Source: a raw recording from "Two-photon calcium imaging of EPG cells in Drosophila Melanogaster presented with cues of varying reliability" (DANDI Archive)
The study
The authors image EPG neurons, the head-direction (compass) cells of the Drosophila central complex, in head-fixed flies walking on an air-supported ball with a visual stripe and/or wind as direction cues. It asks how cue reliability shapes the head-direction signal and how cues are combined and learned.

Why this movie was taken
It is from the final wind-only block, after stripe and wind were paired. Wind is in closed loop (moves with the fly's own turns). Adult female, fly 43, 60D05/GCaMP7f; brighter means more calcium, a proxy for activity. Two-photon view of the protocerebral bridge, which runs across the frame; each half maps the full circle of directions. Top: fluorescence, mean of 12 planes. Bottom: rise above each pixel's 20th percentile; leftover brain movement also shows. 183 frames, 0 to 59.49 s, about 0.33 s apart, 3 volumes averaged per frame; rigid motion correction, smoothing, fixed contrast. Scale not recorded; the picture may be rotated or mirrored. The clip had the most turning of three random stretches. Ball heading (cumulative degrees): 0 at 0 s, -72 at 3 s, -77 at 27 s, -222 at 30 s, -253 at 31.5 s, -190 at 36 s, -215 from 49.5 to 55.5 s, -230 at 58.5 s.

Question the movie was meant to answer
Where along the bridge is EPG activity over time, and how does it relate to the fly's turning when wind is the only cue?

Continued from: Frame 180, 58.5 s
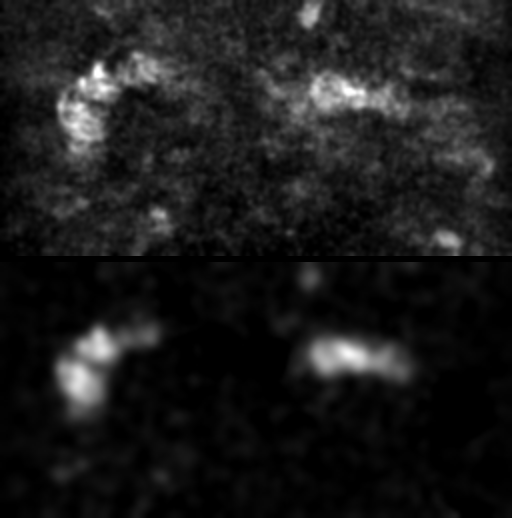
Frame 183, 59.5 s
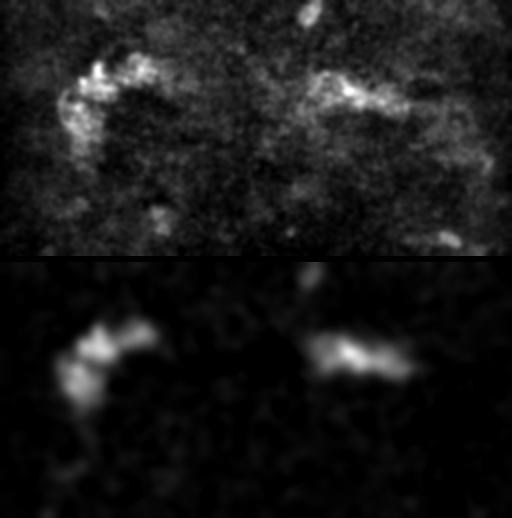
The compass keeps rotating forward, but more slowly, handing activity between EPG cells that are already active. In one half, GCaMP7f falls gradually in the end glomerulus while the farther group toward the midline strengthens unevenly and is clearest at 59.5 s. In the other half, the edge nearest the midline dims, mostly in the last frame, while the outward flank holds. The fading side probably reflects inhibition plus slow indicator decay, so the true firing peak may already lie farther forward than it looks. The off-bridge spots change little.

No ball reading follows 58.5 s, so I cannot say whether the fly is still turning. The bump now lies about where it was at 31.1-31.4 s, when the ball was near -253 degrees, and slightly beyond its place at 30 s, when the ball read -222. Against the last reading of -230 it is therefore a little ahead, by roughly 20 to 30 degrees. A fly still turning forward or a small overshoot would both explain that. Across this minute the compass stays tied to heading without the stripe, usually within half a glomerulus, though wind and self-motion are never separated.

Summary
EPG neurons encode heading as one activity bump, which appears once in each half of the bridge. In other work, recurrent excitation and inhibition maintain it, PEN neurons rotate it, and wind- or vision-driven ring neurons anchor it. Here the bump starts midway along one half and near the outer end of the other. Around 2.3-2.6 s both copies shift the same way as the fly turns. GCaMP7f then fades but leaves a bump in place until about 26 s, while the ball is still, probably because movement drive falls. Activity broadens at 26.8-28.1 s, and by about 30 s the bump has rotated through the wrap points, lighting the opposite end glomerulus. It advances slightly at 31.1 s, reverses from 31.7 s, advances at 33-34.6 s and reverses again at 35 s, each time with the ball. It then holds with small backward swings near 36.9 and 40.2 s, makes a larger backward and forward excursion at 42-44 s, and wavers before settling by about 47.5 s. It stays put until about 55 s, steps forward and back, then moves forward again from 58.2 s.

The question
Largely answered for turning, not for wind. EPG activity occupies two matching places along the bridge, and both move together with the ball. Read as an angle, the bump follows all 40 ball readings at close to one degree per degree (correlation about 0.99). Much of that comes from the two large turns, but from 30 s onward, when the swings are small, the correlation is still about 0.8, with little delay. The largest step is the handover between 28.4 and 30.7 s, as the ball goes from -116 degrees at 28.5 s to -253 at 31.5 s. The reversals at 31-36 s match ball readings of -253, -213, -245 and -190, and the excursion at 42-44 s matches -205, -190 and -217. The bump is still from 3 to 26 s and from 49.5 to 55.2 s, when the ball is too. Only the forward step at 56.5 s has no match, because it falls between two readings. Wind and self-motion change together, so the movie does not show what wind contributes or whether pairing taught it anything.

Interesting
1. The bump weakens over seconds after the first turn, plateaus, and brightens again by 26.8-27.1 s, while the ball still reads -77 degrees. Movement drive may set its strength separately from its position, and may rise before the fly turns. I am fairly sure of the pattern, less of the cause. Full-rate forward and turning speed, with a calcium-insensitive red marker, would separate drive from focus changes.

2. In small swings the bump often moves further than the ball: about 40 against 15 degrees at 42-43.5 s, and 60 against 26 at 58 s. The 1.5 s readings may miss the extremes of each swing, the bridge map may be uneven near its seam, or the compass may overshoot. Confidence in overshoot is low. Full ball traces would test it; wind switched off or offset would show whether wind limits it.

3. At 13.7 s the near-midline peak looks about three times weaker than its partner. Scaled to each glomerulus's own range, most of that gap disappears, so labelling or imaging depth explains much of it. Whether EPG cells sharing a heading still differ in activity is uncertain. Heading-matched comparisons across flies, normalized to a red marker, would test it.

